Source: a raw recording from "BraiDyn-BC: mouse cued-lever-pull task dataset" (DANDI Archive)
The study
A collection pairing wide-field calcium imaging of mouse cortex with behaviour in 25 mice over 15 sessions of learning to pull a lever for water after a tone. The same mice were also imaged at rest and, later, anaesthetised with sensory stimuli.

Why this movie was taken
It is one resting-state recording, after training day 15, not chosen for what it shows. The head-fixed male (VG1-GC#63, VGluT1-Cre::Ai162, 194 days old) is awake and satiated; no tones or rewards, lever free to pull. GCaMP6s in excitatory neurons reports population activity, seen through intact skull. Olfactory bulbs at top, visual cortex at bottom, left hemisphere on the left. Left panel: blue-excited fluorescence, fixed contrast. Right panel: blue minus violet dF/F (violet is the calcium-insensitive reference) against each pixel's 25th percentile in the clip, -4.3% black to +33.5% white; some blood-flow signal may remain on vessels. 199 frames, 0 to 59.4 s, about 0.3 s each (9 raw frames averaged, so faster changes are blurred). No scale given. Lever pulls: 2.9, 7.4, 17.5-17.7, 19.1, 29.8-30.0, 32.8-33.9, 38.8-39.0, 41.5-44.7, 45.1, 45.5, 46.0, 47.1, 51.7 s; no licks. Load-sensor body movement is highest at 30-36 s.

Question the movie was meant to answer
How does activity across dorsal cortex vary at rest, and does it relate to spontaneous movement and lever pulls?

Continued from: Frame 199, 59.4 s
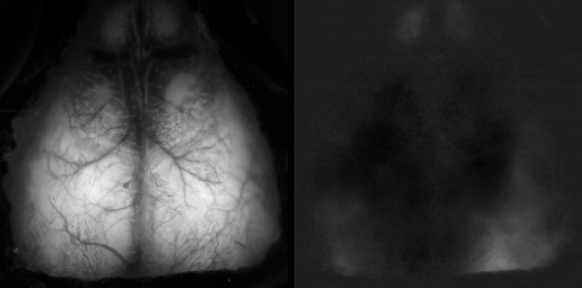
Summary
Excitatory neurons across dorsal cortex fire in networks coupled by callosal, thalamic and arousal inputs; GCaMP6s reports their summed activity, smoothed over about a second. From near-quiet at 0 s, cortex alternates between modest, shifting patterns, often mirrored across the midline, and widespread bursts. Bursts accompany most pulls (3.0, 7.5, 17.7, 20.1, 30.0-30.6, 33.0-33.3, 39.0-39.3, 41.7, 47.1 and 51.6-51.9 s), but a frontal-lateral one at 11.7 s and a visual-dominated, near-cortex-wide one at 26.1 s have no pull. Most start within a frame; activity builds over a second to 20.1 s, and frontal cortex ramps from 38.1 s before the 38.8 s pull. Composition varies: frontal and lateral somatosensory cortex dominate at 39.0 and 46.2 s, visual cortex at 33.0 s. Many bursts drain from front to back, with central somatosensory-parietal or visual cortex lasting longest, although at 47.7-48.0 s most regions fall together. Troughs below baseline follow, probably from withdrawn drive or inhibition, with some blood-volume contribution. During the held pull, most cortex is quiet at 42.9 s while anterolateral frontal cortex fires, peaking at 44.1 s. After 54 s, moderate bilateral activity continues without pulls, ending in right visual cortex at 59.4 s.

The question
Largely answered for this clip, by region. Mean cortical activity follows the load sensor across 2 s periods (rank correlation 0.82), most closely in central somatosensory-parietal cortex (0.91) and hardly in anterolateral frontal cortex (0.24), which is instead raised in periods with pulls. Another resting mouse of the dataset shows a similar split, but in this mouse's task session frontal cortex follows body movement too. The relation is not one-to-one: bursts at 11.7 and 46.2 s come with little body movement, cortex falls into a trough at 32.1 s within the strongest movement period, and regional activity at 54-59 s needs neither pull nor body movement. With 0.3 s averaging, no face or limb video, about a dozen pulls, and slight motion and blood signals remaining, cause and order cannot be settled.

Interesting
First, central somatosensory-parietal cortex is often weak at pull onset, then surges or outlasts frontal cortex when the body moves (8.4, 18.0, 33.9 s), but stays low when it does not (46.2, 47.1 s). It could process limb and trunk feedback. I am confident of the link to movement, less of its cause. Unaveraged frames with limb tracking, and passive paw movement, would test this.

Second, right posterolateral and anterolateral frontal cortex usually exceed the left in bursts (17.7, 44.1, 51.9 s), whereas the dominant visual side alternates: left at 23.4 and 39.9 s, right at 26.7, 30.9 and 59.4 s. One-sided body or visual input or internal dynamics could explain this; uneven optics could favour one side but not the alternation. Confidence is moderate; test with eye tracking, darkness, sensory mapping and more sessions.

Third, anterolateral frontal cortex fires while most other cortex is quiet (44.1, 45.6 s), perhaps supporting forelimb or orofacial output. The pattern is clear but rare, and its function is a guess. Test with force, face and muscle recordings, then brief optogenetic silencing during held pulls.

